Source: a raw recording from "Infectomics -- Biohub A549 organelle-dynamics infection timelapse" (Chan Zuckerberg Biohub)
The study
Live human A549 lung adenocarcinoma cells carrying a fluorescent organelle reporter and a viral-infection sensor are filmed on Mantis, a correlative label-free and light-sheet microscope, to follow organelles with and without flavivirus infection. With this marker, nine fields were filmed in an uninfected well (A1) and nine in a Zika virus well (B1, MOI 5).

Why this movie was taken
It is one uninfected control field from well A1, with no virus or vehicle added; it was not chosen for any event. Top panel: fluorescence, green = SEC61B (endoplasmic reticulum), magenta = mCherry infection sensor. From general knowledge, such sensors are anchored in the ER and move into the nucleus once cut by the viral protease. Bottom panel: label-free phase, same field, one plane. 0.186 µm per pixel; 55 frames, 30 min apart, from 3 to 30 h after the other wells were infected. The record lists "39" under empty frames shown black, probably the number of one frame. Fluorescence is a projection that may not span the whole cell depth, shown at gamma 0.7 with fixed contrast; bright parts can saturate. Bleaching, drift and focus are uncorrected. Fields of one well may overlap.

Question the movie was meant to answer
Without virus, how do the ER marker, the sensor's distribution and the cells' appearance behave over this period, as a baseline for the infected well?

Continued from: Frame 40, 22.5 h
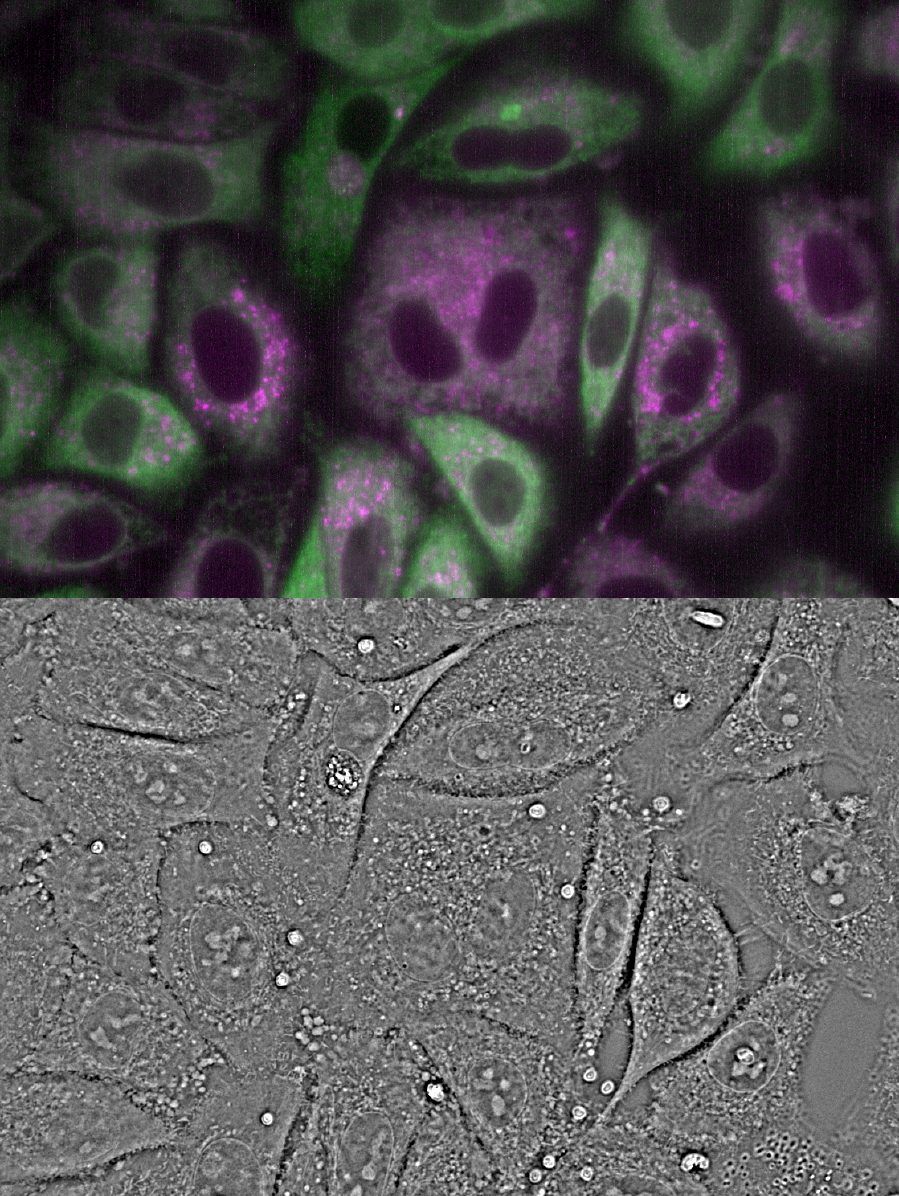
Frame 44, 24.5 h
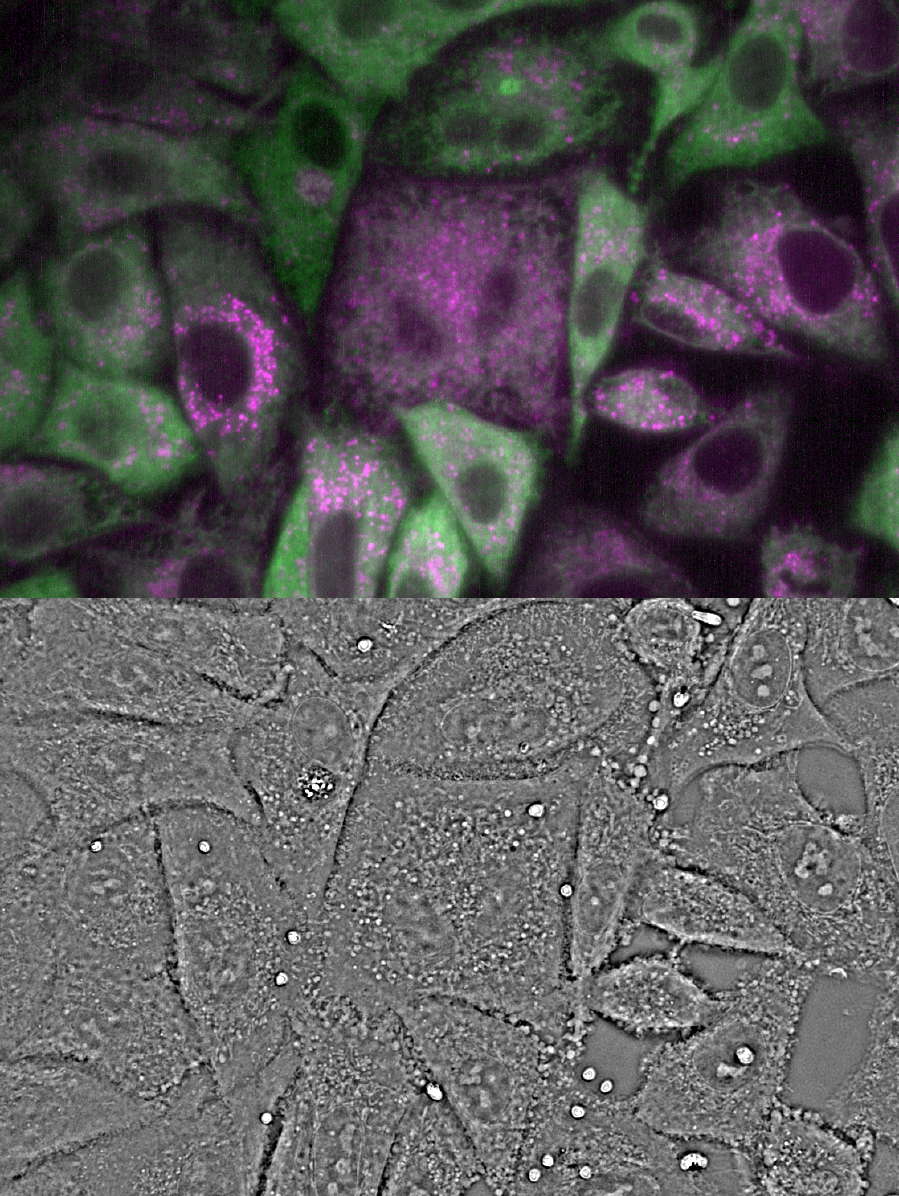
The puncta-rich cell has divided, the eighth clear division seen, so its tailed contraction at 22.5 h was most likely early mitosis; a thin tail does not rule that out. By 23.0 h it was a sphere without its tail, and a narrow, irregular zone free of SEC61B crossed its middle, probably condensed chromosomes with ER and mCherry puncta pushed aside. Two round daughters stood apart by 23.5 h, and by 24.5 h both had flattened into spindles. Puncta reached both, but they cover one nucleus, so its sensor content cannot be judged.

A bright cell at the upper edge also rounded by 23.5 h and blebbed heavily at 24.0 h. By 24.5 h a small cell with a SEC61B-rimmed nucleus lies there, favouring division over apoptosis, though no sister is certain. At the lower edge another cell rounded by 24.0 h, and at 24.5 h it is a ruffled body with an irregular SEC61B-free zone beside its puncta, so it too is probably in mitosis. The puncta-rich cell beside the open substrate has broadened toward the dividing pair.

Haze now covers the binucleate and bilobed nuclei together, as both markers brighten across the field, so a focus shift explains it and not sensor entry.

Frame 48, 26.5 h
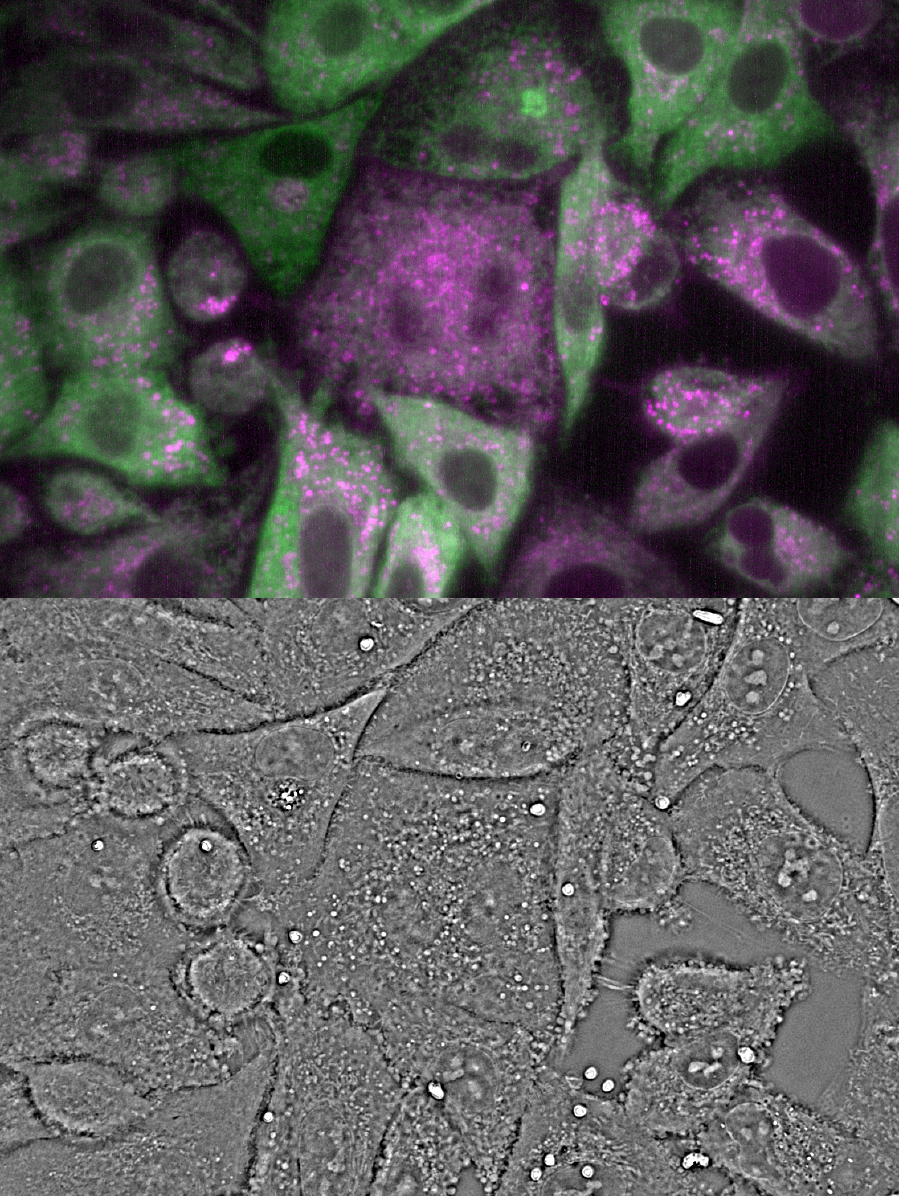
Two more cells have divided, each going from flat to two bodies within about an hour. The cell beside the binucleate one, with a ring of puncta round its nucleus, was spread at 25.5 h, a smooth oval without that nucleus at 26.0 h, and two round daughters at 26.5 h. Puncta reached both and crowd on the sides facing each other, perhaps drawn along microtubules toward the former cleavage plane. A dim neighbour nearer the field edge kept the same pace. Another cell at that edge was round at 26.0 h and is a much smaller body by 26.5 h, so it has probably divided too, with its sister mostly out of view.

The small upper-edge cell has spread and its nucleus has enlarged, supporting division over apoptosis at 24.5 h. One eighth-division daughter now shows a SEC61B-rimmed nucleus beside its puncta, without clear sensor filling, so the earlier uncertainty is eased for that cell.

The rounded cell at the lower edge has flattened and re-formed a deeply lobed nucleus. Beside it sits a separate SEC61B-rimmed sphere about 3 to 4 µm across, most likely a micronucleus. Other work shows that micronuclei form when lagging chromosomes gain their own envelope [PMC7602810], so missegregation in this cell's mitosis is plausible, though DNA is unlabelled and no sister is identified.

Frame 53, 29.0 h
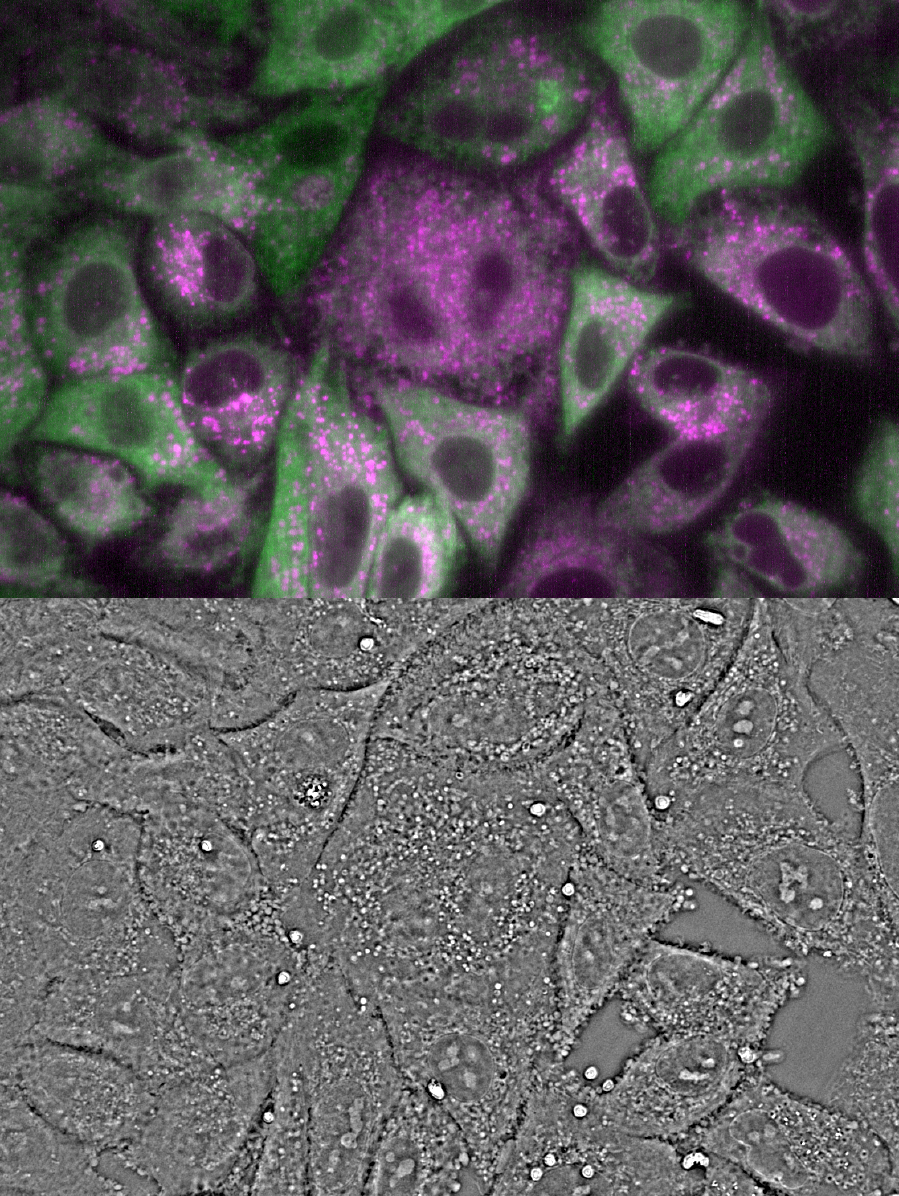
The latest daughters re-entered interphase quickly. The pair beside the binucleate cell was flattening by 27.0 h and had SEC61B-rimmed nuclei by 27.5 h, larger by 29.0 h. Their mCherry puncta have left the facing sides for other positions beside the nuclei, so that crowding was transient, perhaps as interphase microtubules re-formed. The dim pair has also re-spread.

Between 27.0 and 27.5 h the spindle-shaped cell lost its long upper process and recoiled into a short body, probably because adhesions there failed under actomyosin tension. It then extended a point toward the open substrate, while the adjacent eighth-division daughter lengthened into the vacated strip. The separate bare patches between these cells remain open.

The puncta-rich cell beside the patch, probably the other eighth-division daughter, now exposes a nucleus without sensor filling. The lower-edge nucleus is continuous but notched, and its small SEC61B-rimmed companion persists in the notch, as a micronucleus would. A dim lower-edge cell rounded by 28.0 h and was flat again, smaller and with a new nucleus, by 29.0 h; division is likely, but no sister is certain.

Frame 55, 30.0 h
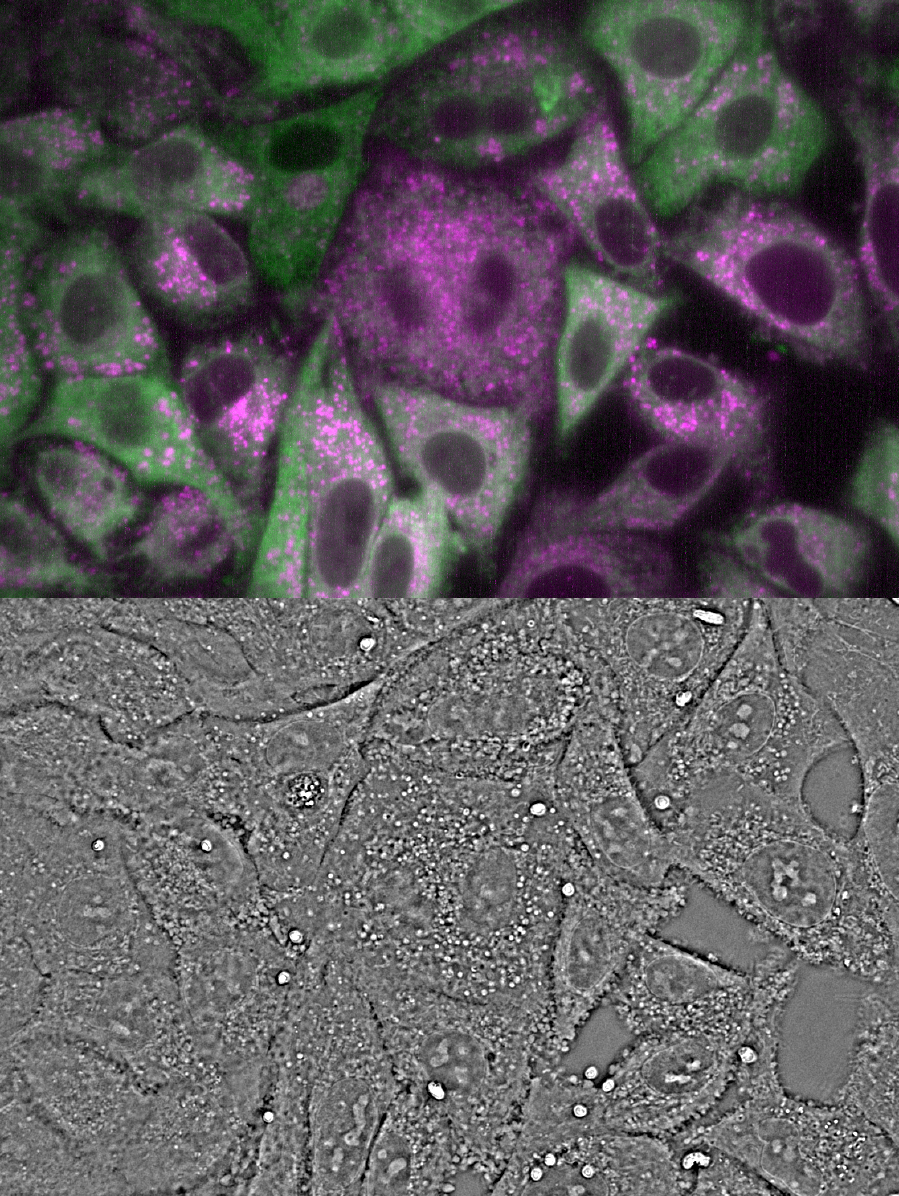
The sheet spends its last hour in interphase remodelling, with no new rounding or division evident. In the latest pair beside the binucleate cell, one daughter's mCherry puncta have drawn from a scattered arc into a tight cluster against its nucleus, while its sister's stay juxtanuclear. Dynein-driven transport toward the centrosome would explain this, though neither is labelled. The puncta-rich cell beside the patch does the reverse, loosening its dense cluster around much of the nucleus, so vesicle position varies from cell to cell without virus. The bare patches persist with little change.

Two nuclei, a bilobed nucleus, a dense SEC61B patch, an engulfed-looking inclusion and a probable micronucleus still mark individual uninfected cells.

Across ten clear divisions and several likely ones at the field edges, no nucleus has clearly filled with sensor. The baseline therefore includes mCherry puncta, faint nuclear haze and repeated rounding; in the infected well, sustained nuclear filling would be more informative than any of these.

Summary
These uninfected A549 cells stay a living, cycling epithelial-like sheet. SEC61B marks an ER continuous with the nuclear envelope, while the mCherry sensor gathers mainly in juxtanuclear puncta, possibly lysosomes. Ten divisions were clear, the first reaching cytokinesis by 5.5 h and the last two by 26.5 h; an earlier one at the field edge (3.0–4.0 h) and several later edge roundings were probably divisions too. Each cell drew in, leaving retraction fibres, lost its oval nucleus and split, typically within an hour. In two cells checked, the faint nuclear mCherry haze fell by about half at mitotic entry, as a small soluble pool escaping through the opening envelope would. SEC61B-rimmed nuclei usually returned within one to two hours, then enlarged, as envelope resealing and nuclear import would produce. ER and usually puncta passed to both daughters, though unevenly at 7.0 h. Between divisions, cells fanned out and narrowed, recoiled (27.0–27.5 h), spread over open substrate and repositioned their puncta, presumably through actomyosin, adhesion turnover and microtubule transport. The main bare patch shrank from about 1,100 to under 200 µm² but never closed. Whole-sheet shifts between frames were stage drift, not migration.

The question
Largely answered for this field. Without virus, SEC61B keeps outlining nuclei and peripheral ER, and no interphase nucleus clearly fills with sensor from 3.0 to 30.0 h, through repeated divisions. By contrast, in one Zika-well field most nuclei brightened with mCherry by about 15 h, and four measured at 30.0 h held three to eight times their surroundings, so sustained nuclear filling is the informative contrast. Appearance is not constant: cells round, spread and divide. Nuclear haze comes and goes mainly with imaged depth, since brightness rises and falls in step in other fields. Across the field SEC61B signal roughly halved by 12.5 h and the mCherry-to-SEC61B ratio doubled over the movie, as in a second uninfected field; bleaching is uncorrected, so this is not a measure of protein change. Puncta hide some nuclei, and few fields were compared.

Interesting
1. The binucleate cell and the cell with the bilobed nucleus never divided from 3.0 to 30.0 h, while many neighbours did. Tetraploid arrest is possible, since A549 cells have wild-type p53 [PMC6835885], but a general tetraploidy checkpoint is disputed [PMC554097], and two cells over roughly one cycle are weak evidence. Test: DNA content, p21 staining and longer tracking, with p53 knockdown.

2. The binucleate cell grew more granular gradually from about 13 h, and its mCherry-to-SEC61B ratio rose about fourfold over the movie, twice the field's change. Lipid droplets, lysosomal expansion or ageing could explain it; bleaching could account for the shared part but not readily for the excess. Test: neutral-lipid and LAMP1 labels, with dose-matched imaging controls.

3. An mCherry-hazed, granular inclusion arrived at 10.0 h with a mCherry-poor cell that settled at the upper edge, and stayed inside it to 30.0 h, beside its nucleus. Engulfed cell material being slowly digested is plausible, with moderate confidence; in the same field, a dense SEC61B patch persisted separately in the bilobed cell. Test: LAMP1, DNA and pH probes for the inclusion, and electron microscopy for both structures.

4. A lower-edge cell that rounded at 24.0 h re-formed a lobed nucleus with a probable micronucleus by 25.5 h, suggesting chromosome missegregation without virus. Test: a chromatin label.

